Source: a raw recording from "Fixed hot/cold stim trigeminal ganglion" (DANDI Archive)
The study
Two-photon calcium imaging of larval zebrafish in flowing water warmed and cooled in a fixed sequence, aimed at the trigeminal ganglion (somatosensory neurons of the head); the description also names the lateral hypothalamus.

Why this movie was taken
One of many recordings, several planes per fish, each with its own run; not chosen for its content and may be uneventful. Fish 53, 6 days old, nac -/-; Elavl3-H2B:GCaMP6s, plane index 2. Neuronal nuclei brighten as calcium rises. The file name says 'vglut', possibly an unlisted second label. Single panel, one optical plane; neighbouring brain and ganglia may be included and nothing is labelled. 0-1073 s, 198 frames, 13 raw frames (5.4 s) averaged each, so brief events are blurred. 0.434 µm per pixel, field about 167 µm; smoothed, fixed contrast, gamma 0.75. No motion or bleaching correction: sideways or depth shifts can mimic activity. Water, roughly linear between points: 24.9 °C at 0 s, 19.1 at 78, 25.6 at 115, 24.5 at 136, 31.2 at 171, 29.1 at 195, 34.2 at 226, 32.1 at 314, 19.1 at 413, 18.4 at 499, 25.2 at 544, 25.6 at 626, 32.6 at 667, 31.9 at 743, 25.6 at 807, 24.8 at 862, 18.6 at 926, 18.3 at 970, 29.2 at 1021, 25.8 at 1052, 32.3 at 1073.

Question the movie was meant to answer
Do neurons in this plane change brightness with water temperature and, if so, which ones and when?

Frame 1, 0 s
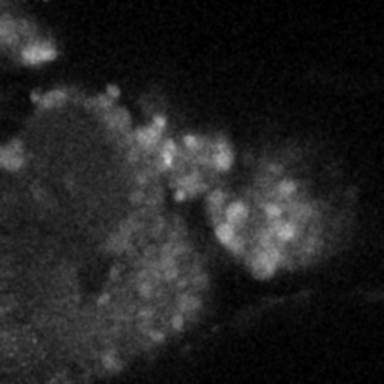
The trigeminal ganglion gathers the sensory neurons that innervate the head skin and carry temperature, touch and noxious signals into the hindbrain. It is probably the compact, rounded cluster lying outside the brain, across a dark cleft from it. Its brightest nuclei look about 8-10 µm wide, larger than most in the brain beside it, which fits big sensory somata. The brain holds crowded, dimmer nuclei bordering a smooth dim area, probably neuropil, where a histone-bound sensor leaves little signal. A smaller cluster between the two could be ganglion or brain; nothing labels it.

In other work on larval zebrafish, noxious heat excites trigeminal neurons through channels such as Trpv1, and losing Trpa1b spares those heat responses (PMC12633415; heat-driven locomotion is also spared, PMC5912907). In mammals TRPM8 detects mild cooling (PMC7468449). Firing then admits calcium, which reaches the nucleus and brightens GCaMP6s over seconds. The water sequence therefore asks which cells follow heat, cold or the rate of change, and whether brain cells echo them.

The fish now sits near 24.9 °C, just before cooling toward 19 °C. Several ganglion nuclei and a few in the intermediate cluster already outshine their neighbours, but one frame cannot separate resting calcium or ongoing firing from differences in sensor expression or focal depth. This is the baseline; no thermal response can be claimed yet.

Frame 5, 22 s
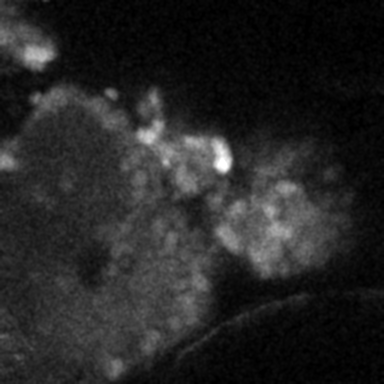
The tissue is moving through the focal plane as cooling begins, and this probably explains most of the change. One or two nuclei at the outer edge of the intermediate cluster brighten steadily from 5 s and by 22 s outshine every other nucleus in the ganglion and cluster. Over the same seconds a thin sheet, probably skin or another covering layer, comes into focus, nuclei emerge on a small stalk above the cluster, and the dark gap in the brain changes shape. The pair is therefore probably rising into the plane.

A cold response is possible but poorly supported, because the water has fallen only about half a degree, from 24.9 to 24.4 °C. If it is calcium, the slow climb would fit sustained firing, since the nuclear sensor sums spikes over seconds.

The same shift probably explains why several main ganglion nuclei dim and change outline, though loss of warmth-driven firing is possible. The main ganglion shows no clear recruitment by this mild cooling. A true cold response in the pair should fade on rewarming after 78 s.

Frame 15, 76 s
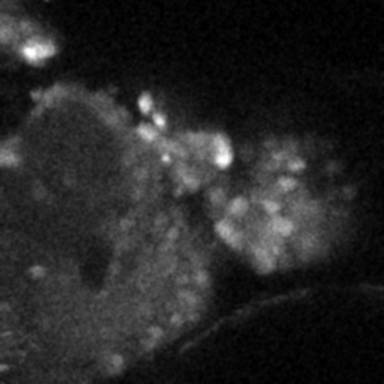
Cooling to about 19 °C does not recruit the main ganglion as a whole; any cold response is confined to a few cells. The bright pair in the intermediate cluster holds near its earlier level, then looks slightly smaller and dimmer by 76 s, while the water is still cooling. Its activity, if calcium, therefore does not simply track falling temperature; it could be adapting, or the cells could be leaving the plane.

Two nuclei on the stalk brighten in sequence, the outer by 38-49 s and its neighbour by 65 s, and both persist. They could be colder-threshold neurons, but the brain's dark gap keeps enlarging and new nuclei appear across the ganglion's upper part, so continued depth drift may be exposing them.

Shorter changes are harder to blame on slow drift: a brain-edge nucleus flares at 38 s and is dim by 49 s, and a ganglion nucleus peaks around 60 s and is gone by 76 s. These are probably brief firing bouts, not yet linked to cold.

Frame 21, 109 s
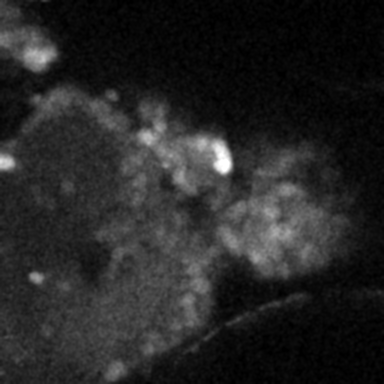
The pair at the edge of the intermediate cluster fails the simple cold-cell test. Its nuclei dim as rewarming begins, reaching a low around 87-93 s (about 21-22.5 °C), then climb to their brightest of this interval by 109 s, near 25.4 °C. If this is calcium, renewed firing during warming would fit cells sensitive to warmth or to temperature change better than cold-driven cells. The brightening coincides, however, with the covering sheet sharpening and the brain's dark gap changing shape, so refocusing probably produces most of it.

The two stalk nuclei fade in order, the outer first, within about 10 s of rewarming, and its neighbour by about 103 s, as loss of cold drive predicts. Their outlines also dissolve, so they are probably at least partly leaving the plane.

Two adjacent upper ganglion neurons flare together, peaking at 82 s and fading by 93-98 s, while the nuclei around them change little, so a shared firing bout is probable. The main ganglion then blurs without clear recruitment by warming. Two small sources on the brain side brighten by 103-109 s, possibly active neurons, but temperature and depth are changing together.

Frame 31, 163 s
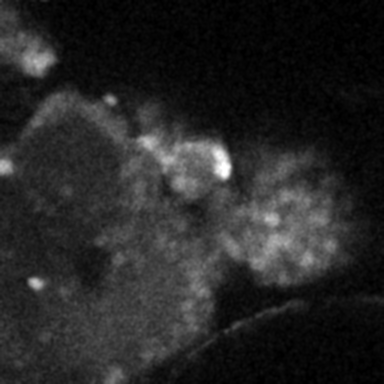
A few neurons respond as the water turns and warms from about 24.5 to 30.8 °C, and the ganglion is then briefly active as a group. At 147 s (about 27.3 °C) a source on the ganglion's upper side flares and is almost gone by 153 s, while a nucleus on the brain-facing upper edge of the intermediate cluster brightens, holds through 158 s and has faded by 163 s. Tissue depth changes little at that moment, so firing at warming onset is plausible. The upper source's curved tail and rapid loss also leave room for a passing fluorescent object.

At 163 s the central ganglion nucleus and at least five others, some along the lower and outer margins, brighten together, lifting the ganglion's mean signal about 10% above the frames on either side while the brain does not rise. Nearly synchronous firing in warm water is probable, driven by heat or by movement and touch. The plane is also shifting, so refocusing may add to it.

The bright pair stays bright through the slight cooling to 136 s and shows no obvious further rise, which weakens my warmth-sensitive reading, although display saturation could hide a rise.

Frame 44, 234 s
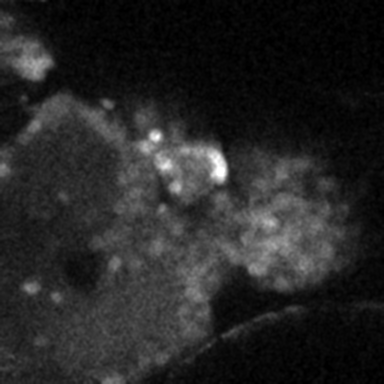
Warmth briefly recruits a group of ganglion neurons. At 191 s at least five nuclei, from the lower ganglion to its outer edge, brighten together and are dim again by 196 s; the ganglion's mean signal rises about 13% above both neighbouring frames while the brain stays flat. The plane changes little, so nearly synchronous firing explains this better than refocusing. The water was near 29.5 °C, dipping between two warm peaks, so heat is one possible drive; a struggling fish stimulating its own skin is another. Three of these nuclei flare again, weakly, at 229 s near the 34 °C peak.

A small nucleus on the intermediate cluster's brain-facing edge rises between 158 and 174 s and stays bright to 234 s although the plane changes repeatedly. That is how a tonic warmth-sensitive neuron would behave. A tiny source at the adjacent brain edge, brightest at 180-191 s, instead comes and goes with tissue depth.

The central ganglion nucleus is lost by 174 s, brightest at 212 s (about 33 °C) and dimmer by 223 s; depth changes with it, so any heat response is modest. An upper ganglion source flares at 223 s. The inner stalk nucleus is brilliant at 234 s, but it also brightened during the first cooling, which argues against heat specificity.

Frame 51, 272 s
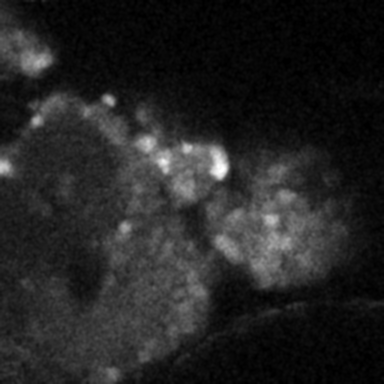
Sustained heat, easing only from about 34 to 32 °C, keeps no broad population of ganglion neurons visibly active. The inner stalk neuron that was brilliant at 234 s holds through 240 s, dims clearly by 245-251 s and is lost by 272 s. Its early fade comes while the surrounding tissue changes little, so it probably reflects a firing bout ending and nuclear calcium clearing. The lower ganglion nucleus that led the 191 s burst brightens again, alone, at 256 s.

The nucleus on the intermediate cluster's brain-facing edge, by contrast, stays bright throughout, as a tonic warmth-sensitive neuron should.

From about 261 s the brain's dark gap lengthens, several brain nuclei vanish and the ganglion's brain-facing edge is redrawn. An elongated ganglion-edge nucleus and several brain-margin nuclei that now stand out are therefore probably at least partly entering focus. The central ganglion nucleus also sharpens with this shift, as before, which further weakens heat as its main cause. A brain-side nucleus is bright at 261 s, faint at 267 s and bright again at 272 s, probably intermittent firing. The bright pair stays near saturation.

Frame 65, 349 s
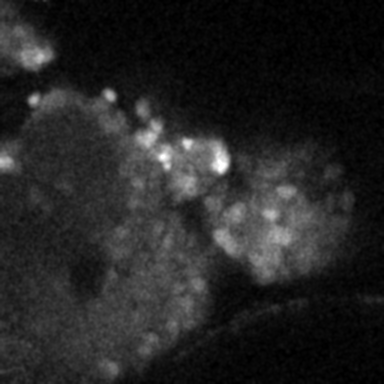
The ganglion shows no broad population response as the water eases to about 32 °C, then falls quickly to roughly 28 °C. The central ganglion nucleus stays bright throughout, which further argues against sustained heat drive. Two cells in the intermediate cluster, one on its brain-facing edge and one on top, also remain bright and have yet to dim with cooling.

The clearest probable calcium event comes before the fast cooling: two neighbouring upper ganglion nuclei are bright at 300-305 s but inconspicuous at 283 and 310 s, while the nuclei around them barely change. They lie within about 3 µm of the two that flared together at 82 s in cold water, so they are probably the same pair, firing spontaneously or to touch. The intermittent brain-side nucleus flickers weakly until about 310 s and then falls quiet as the steady heat ends.

During cooling both stalk nuclei brighten by 349 s, the inner slightly ahead. This resembles the first cooling and could be a repeated cold response, if these are the same cells. But the tissue shifts about 2-3 µm, and ganglion-edge nuclei and a brain-margin nucleus emerge together, so depth movement, possibly itself temperature-linked, could produce the same repeat.

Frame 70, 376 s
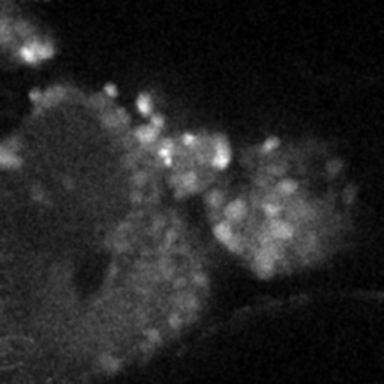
The outer stalk neuron is now the strongest candidate for a cold response. Its nucleus climbs steadily from 349 s and is brilliant by 376 s, as the water falls from about 28 to 24 °C. The adjoining stalk nucleus rises with it to about 365 s but then fades while the outer one keeps climbing, which argues against simple refocusing of the whole stalk. If this is the cell seen in the first cooling, it brightens here in warmer water but again after a drop of a few degrees, so it probably senses cooling rather than a fixed cold threshold.

A neuron at the ganglion's upper edge is barely visible at 365 s, faint at 370 s and bright at 376 s. A nucleus at the same spot, within about 1 µm, flared at 60 s during the first cooling, so this may be a second cooling-sensitive cell. The upper flares seen during warming lay at different spots.

The rest of the ganglion is not broadly recruited. Its brain-facing nuclei sharpen as the brain's dark gap deepens and tissue shifts about 2 µm, so depth drift still contributes. The bright pair dims slightly.

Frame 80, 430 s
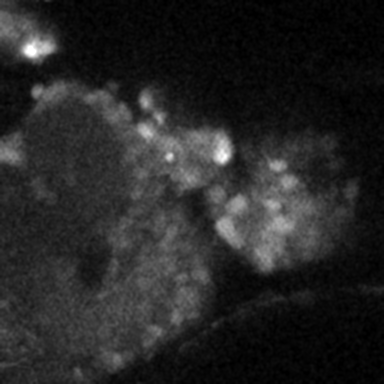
The strongest cold-linked activity is transient: the outer stalk neuron stays brilliant through 392 s, then dims from 398 s to about half its peak by 409-414 s, before the water bottoms near 19 °C, and holds that lower level to 430 s. The adjoining stalk nuclei change less, so falling calcium is more likely than the whole stalk leaving focus. A phasic cooling response that adapts onto a weaker cold-maintained level would fit, as would an unrelated firing bout. In the first cooling the probable same cell stayed bright until rewarming began, so the repeat is imperfect.

The two intermediate-cluster cells that stayed bright through the heat now fade, the one on top and the one on the brain-facing edge both mostly between 381 and 409 s, while a small neighbour of the second persists. Loss of warm drive, with a lag behind the water, fits. The upper-edge ganglion neuron is gone by 387 s, marking a brief bout.

A different upper ganglion neuron is faint at 414 s, clearer at 419 s and bright by 430 s, with the water steady near 19 °C. It could be a cold-level cell, but tissue shifts about 2 µm and some outlines change, so depth may contribute. The ganglion as a whole remains unrecruited by cold.

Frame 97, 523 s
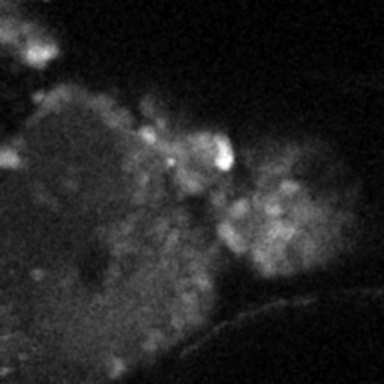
Steady cold near 18-19 °C leaves the ganglion without broad recruitment, and the upper neuron that was bright at 430 s does not hold: its nucleus fades by 447 s and is nearly lost by 463 s in equally cold water. This weakens my suggestion that it reports cold level; a short bout or rapid adaptation fits better. The outer stalk neuron keeps about half its peak brightness to 474 s and fades by 496 s.

At 490 s two adjacent upper nuclei flare, then vanish by 507 s while a nearby nucleus stays steady, so a shared firing bout is probable. The brighter lies about 5 µm from the 430 s cell, so it may be a neighbour. The two lie within about 3 µm of the pair that fired together at 82 s and at 300 s, in water of 20 and 32 °C, so they are probably the same cells and do not report temperature.

A brain-side nucleus brightens between 463 and 479 s, holds through 490 s and then weakens, possibly a cold-period response. Early rewarming to about 22 °C recruits no clear group. Both stalk nuclei blur together as tissue shifts 2-3 µm, suggesting they leave focus. The bright pair looks stronger before rewarming begins, further weakening its warmth-sensitive reading.

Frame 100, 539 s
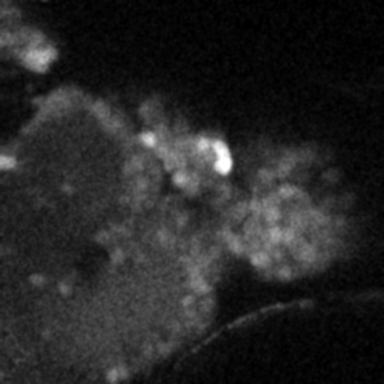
Rewarming from about 22 to 24.4 °C triggers no clear firing in the ganglion; most of what changes here is probably the tissue changing depth. Two nuclei on the ganglion's brain-facing edge, one of them elongated, fade and dissolve steadily, while nuclei along its lower margin become distinct by 534-539 s. In the brain, the dark gap changes shape and a nucleus emerges beside it over the same seconds. Gains and losses this gradual and simultaneous across separate tissues, with a shift of about 2 µm, fit a new optical section better than neurons switching on and off.

In the intermediate cluster, the nucleus beside the bright pair and another on the lower, brain-facing side strengthen, while a small neighbouring source is lost by 534 s. Warming-driven calcium could contribute, but refocusing explains all three. The pair stays near saturation. Tissue movement also accompanied the first rewarming, so temperature-linked motion could mimic a repeatable warm response.

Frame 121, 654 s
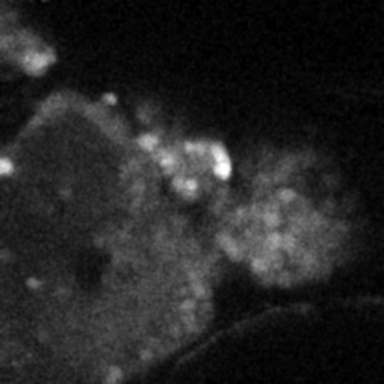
Neurons here fire in bouts even while the water is nearly steady at 25-25.6 °C, so much of this activity is probably spontaneous or touch-driven. A nucleus at the ganglion's outer upper edge is faint at 539 s, brilliant at 577 s and nearly lost by 599 s. In the intermediate cluster, a nucleus on the lower, brain-facing side climbs by 577 s, peaks at 588-599 s and partly fades by 615 s, with little change in its surroundings, so calcium fits better than refocusing.

A stalk nucleus, probably the outer one, brightens to about half its cooling peak at 610-621 s, weakens by 632 s and is lost by 654 s. If so, my cooling-sensor reading weakens, since it can brighten without cooling. A small brain-margin source appearing by 599 s persists.

Warming to about 31.7 °C by 654 s recruits no sustained ganglion population, but at 643 s (about 29 °C) at least four ganglion nuclei brighten together for one frame, lifting the ganglion's mean about 4% above its neighbours while the plane barely changes. This is a weaker version of the group bursts at 163 and 191 s, again in warm water. On the intermediate cluster's brain-facing edge, the nucleus that stayed bright through the earlier heat begins to rise again, as a warmth-sensitive cell should.

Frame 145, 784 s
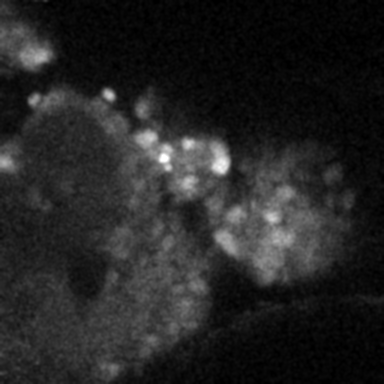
Strong warming keeps no sustained ganglion population active, but it again evokes a brief group burst: at 697 s, near 32.3 °C, at least five ganglion nuclei brighten together for one frame, raising the ganglion's mean about 7% above its neighbours while the brain stays flat. The lower and outer nuclei match those of the 191 s burst. A weaker rise at 675 s coincides with changing depth: the elongated edge nucleus vanishes, brain nuclei appear, and much of this reverses by 719 s.

Two other cells follow the heat. The nucleus on the intermediate cluster's brain-facing edge climbs from 654 s, holds through the plateau and is brilliant by 784 s, repeating its earlier heat-long brightening. A brain-side nucleus, active in the steady heat at 261-310 s, flickers again from 697 to 752 s at 31-32 °C. The nucleus on the lower, brain-facing side of the cluster is brilliant at 697 s and dim by 719 s, but it peaked near 25 °C at 599 s, so it is not heat-specific.

As the water cools to about 28 °C, ganglion-edge nuclei and a brain-margin source strengthen gradually, probably through movement. The outer stalk nucleus rises only at 784 s, later and more abruptly, so cooling activity may be starting. The bright pair dims slightly, as it did at 376 s.

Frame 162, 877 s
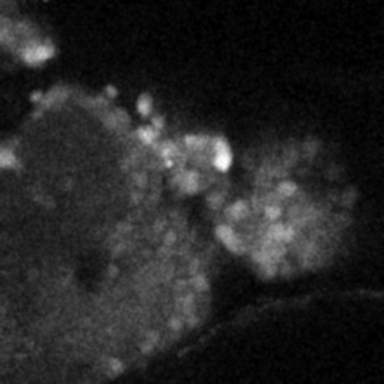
Cooling slows, pauses near 25 °C, then restarts, and the ganglion still shows no broad recruitment. The clearest calcium change is loss of warm drive: the small nucleus on the intermediate cluster's brain-facing edge, bright since the water warmed near 660 s, stays brilliant through 833 s, dims from 839 s and is much weaker by 871-877 s, while its small neighbour persists. It outlasts the return to 25 °C by about half a minute, so it lags the water, as in the earlier cooling; slow adaptation of warmth-driven firing and nuclear calcium clearance would fit.

The outer stalk nucleus brightens as the water cools, is distinct at 790-828 s, fades by 844-861 s near steady temperature, and is bright again at 877 s as cooling resumes. The ganglion-edge nuclei do not fade with it at 844-861 s, so this revives the cooling-sensor reading. An adjoining nucleus emerges at 877 s and tissue shifts about 2 µm, so movement may still contribute.

A cell at the brain's margin flares at 833-844 s, peaking near 839 s, and is fading by 850 s, probably a brief bout. The bright pair dims by 801-817 s, then recovers by 844-861 s without rewarming, so it does not follow temperature level.

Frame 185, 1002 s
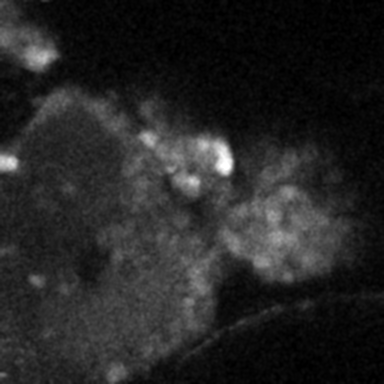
The outer stalk neuron repeats its cooling-linked activity, strengthening the case for a phasic cooling sensor. Its nucleus is brilliant by 882-899 s (about 21 °C at 899 s), remains bright at 920 s, then dims strongly by 937 s as the water levels near 18.5 °C. Adjoining stalk and ganglion nuclei change much less, so adapting firing and calcium clearance fit better than refocusing; its earlier brightening in steady water still prevents calling it cold-specific.

An upper-edge ganglion neuron also brightens at 899-920 s and fades by 937 s. It lies within about 1 µm of the nucleus that flared at 60 and 376 s, so it has now fired in all three coolings below 24 °C and is a second, cleaner cooling candidate. A nucleus on the ganglion's outer rim flares at 882-893 s, not yet repeated, and a nucleus at the base of the stalk is brilliant at 964-975 s in steady cold. The small source that persisted on the intermediate cluster's brain-facing edge peaks around 920-937 s and weakens by 980 s, possibly a slower cold-period response.

By 1002 s, rapid rewarming to about 27.7 °C accompanies a roughly 2 µm shift. Ganglion-edge nuclei dissolve while a lower cluster nucleus and brain nuclei strengthen, resembling earlier rewarming, so depth movement probably dominates. No broad ganglion recruitment appears.

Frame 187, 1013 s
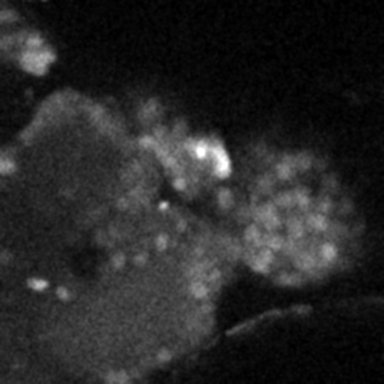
Rapid rewarming from about 27.7 to 29 °C coincides with a large change of tissue depth, which brings a new set of ganglion cells into the plane. By 1013 s many separate nuclei replace the blurred mass seen at 1002 s, the ganglion's brain-facing edge recedes, new brain nuclei emerge, the dark gap softens and the skin-like sheet shortens. Neurons switching on would not redraw all these tissues together.

A brief group burst probably rides on top. At 1013 s at least four nuclei in the upper and outer ganglion stand out, the outer one most, at spots that also flared at 191 s, and the ganglion's mean jumps about 9% while the brain's falls slightly. Refocusing alone would not favour these returning cells.

The nucleus atop the intermediate cluster, next to the bright pair, rises at 1008 s and is brilliant by 1013 s while the pair changes little. If it is the nucleus that strengthened near 539 s, it has brightened in another warming phase, but refocusing accompanied that too. The cluster's lower, brain-facing nucleus dims meanwhile, despite continued warming. The tiny source at the adjacent brain edge reappears; it did so at 174-191 s and, more weakly, at 550-566 s in 25 °C water, so it probably marks this depth rather than heat.

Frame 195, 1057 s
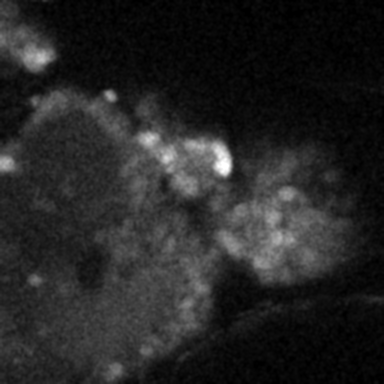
The group burst around the brief warm peak near 29 °C ends within one frame: by 1019 s the outer ganglion nucleus and at least three others that stood out at 1013 s have dimmed, and the ganglion's mean is back to its earlier level although the plane has not yet reverted. That separates brief shared firing from the depth change.

The nucleus on the intermediate cluster's brain-facing edge brightens steadily from 1013 to 1046 s, the slow rise it showed in both earlier warm periods, and so behaves again as a warmth-sensitive cell that lags the water. The outer stalk neuron probably flares at 1046 s for one frame as the water cools past 26.5 °C, after being out of clear view.

The tiny brain-edge source is brightest at 1019-1029 s and fades by 1046 s as the plane shifts, as in its earlier appearances, so depth explains it better than the warm pulse. A brain-side nucleus dims at 1019 s and returns at 1029 s, suggesting intermittent activity.

The nucleus atop the cluster stays bright through 1040 s despite cooling to about 27 °C, then is lost by 1051-1057 s as the elongated ganglion-edge nucleus returns, the dark gap lengthens and the sheet fades. This undoes much of the warming shift, leaving that nucleus's heat sensitivity unresolved.

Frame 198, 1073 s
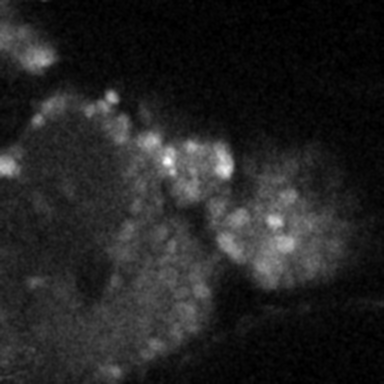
Rapid warming from about 27 to 32 °C ends the recording without sustained recruitment of the ganglion. The small nucleus on the intermediate cluster's brain-facing edge climbs again from 1057 s and is brilliant by 1068-1073 s. It has now been bright in every warm period and dim in every cold one, outlasting each long warm period by tens of seconds, so it is the best warmth-sensitive candidate, although nothing shows whether it belongs to ganglion or brain.

Two central ganglion nuclei stand out most at 1073 s, possibly from heat-driven firing; the upper one also peaked at 163, 212 and 648 s as fast warming passed 30-33 °C. But the elongated ganglion-edge nucleus sharpens, several brain-margin nuclei emerge, the dark gap lengthens and the skin-like sheet fades, so refocusing probably contributes. This change of depth continues the one seen during cooling, so depth lags the water by some 20 s, whereas the tissue's sideways position has followed water temperature closely throughout. The bright pair dims despite warming.

Overall, this plane offers one persistent warmth-following cell, two cooling candidates in the outer stalk and upper-edge neurons, and brief group bursts of the ganglion in warm water.

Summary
Trigeminal sensory neurons carry temperature, touch and noxious signals from head skin to hindbrain. In other work, larval zebrafish trigeminal neurons use channels such as Trpv1 for noxious heat, and heat responses survive loss of Trpa1b (PMC12633415). Here, the nuclear sensor would report their firing as calcium that builds and clears over seconds.

Neither cold near 18-19 °C nor heat to 34 °C held the presumed ganglion active. Instead, groups of its neurons brightened together for single frames at 163, 191, 643, 697 and 1013 s, raising the ganglion's mean 4-13% above its neighbours while the brain did not rise. All five fell at 28.8 °C or above. A small nucleus on the intermediate cluster's brain-facing edge followed warmth for minutes: bright from 169 to 387 s and 660 to 855 s, and again by 1073 s, and dim in cold. The outer stalk neuron brightened in every long cooling, at 38-82, 354-403, 790-828 and 877-926 s, but also, half as strongly, at 610-621 s in nearly steady water. An upper-edge ganglion neuron flared only at 60, 376 and 899-920 s, always during cooling below 24 °C.

The bright pair stayed mostly saturated and followed tissue depth. The tissue repeatedly changed depth, so many other apparent responses remain doubtful.

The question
Yes for a few neurons, with limits. The brain-facing edge nucleus is the clearest: its brightness correlates 0.92 with water temperature smoothed over about a minute and not at all with focal depth, and a nucleus at the same position does the same in two other planes of this fish. Whether it is ganglion or brain is unknown. A brain-side nucleus flickered mainly in steady heat (229-310 and 697-752 s) and is a weaker candidate.

For cooling, the outer stalk neuron and the upper-edge ganglion neuron both repeated. The stalk cell's 610 s brightening weakens its specificity; the upper-edge cell's three flares are cleaner but brief.

The warm-water bursts link ganglion activity to heat only loosely: another plane of the same fish bursts mostly in warm water too, but also once near 24 °C, and another fish bursts at 23-27 °C. Not everything that changes with warming is calcium: the tiny brain-edge source and the bright pair changed with depth.

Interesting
1. The tissue moves with temperature. Its sideways position tracks the water closely (correlation 0.98, about 0.35 µm per °C, 6 µm in all), and its depth follows recent temperature change with a delay of about 20 s. Three other recordings, one from another fish, also move with temperature. Expansion of the mount or objective is likelier than muscle tone. I am confident of the movement, unsure of its cause. Image volumes with a calcium-insensitive nuclear marker and fixed beads.

2. Ganglion neurons fire together briefly in warm water, with several of the same nuclei returning at 191, 697 and 1013 s. Heat may drive them directly, or make the fish struggle and stimulate its own skin. Separately, two adjacent upper neurons flared together at 82, 300 and 490 s, at 20, 32 and 18.5 °C. Confidence is high that the bursts occur, low about their drive. Record tail movement, then repeat in paralysed fish.

3. The warmth-following nucleus outlasted the heat by tens of seconds in two coolings. It could be a slowly adapting warm sensor or an integrator of warm input. Confidence is high in the association, low in its identity. Label the ganglion, and test steps of different length and rate.

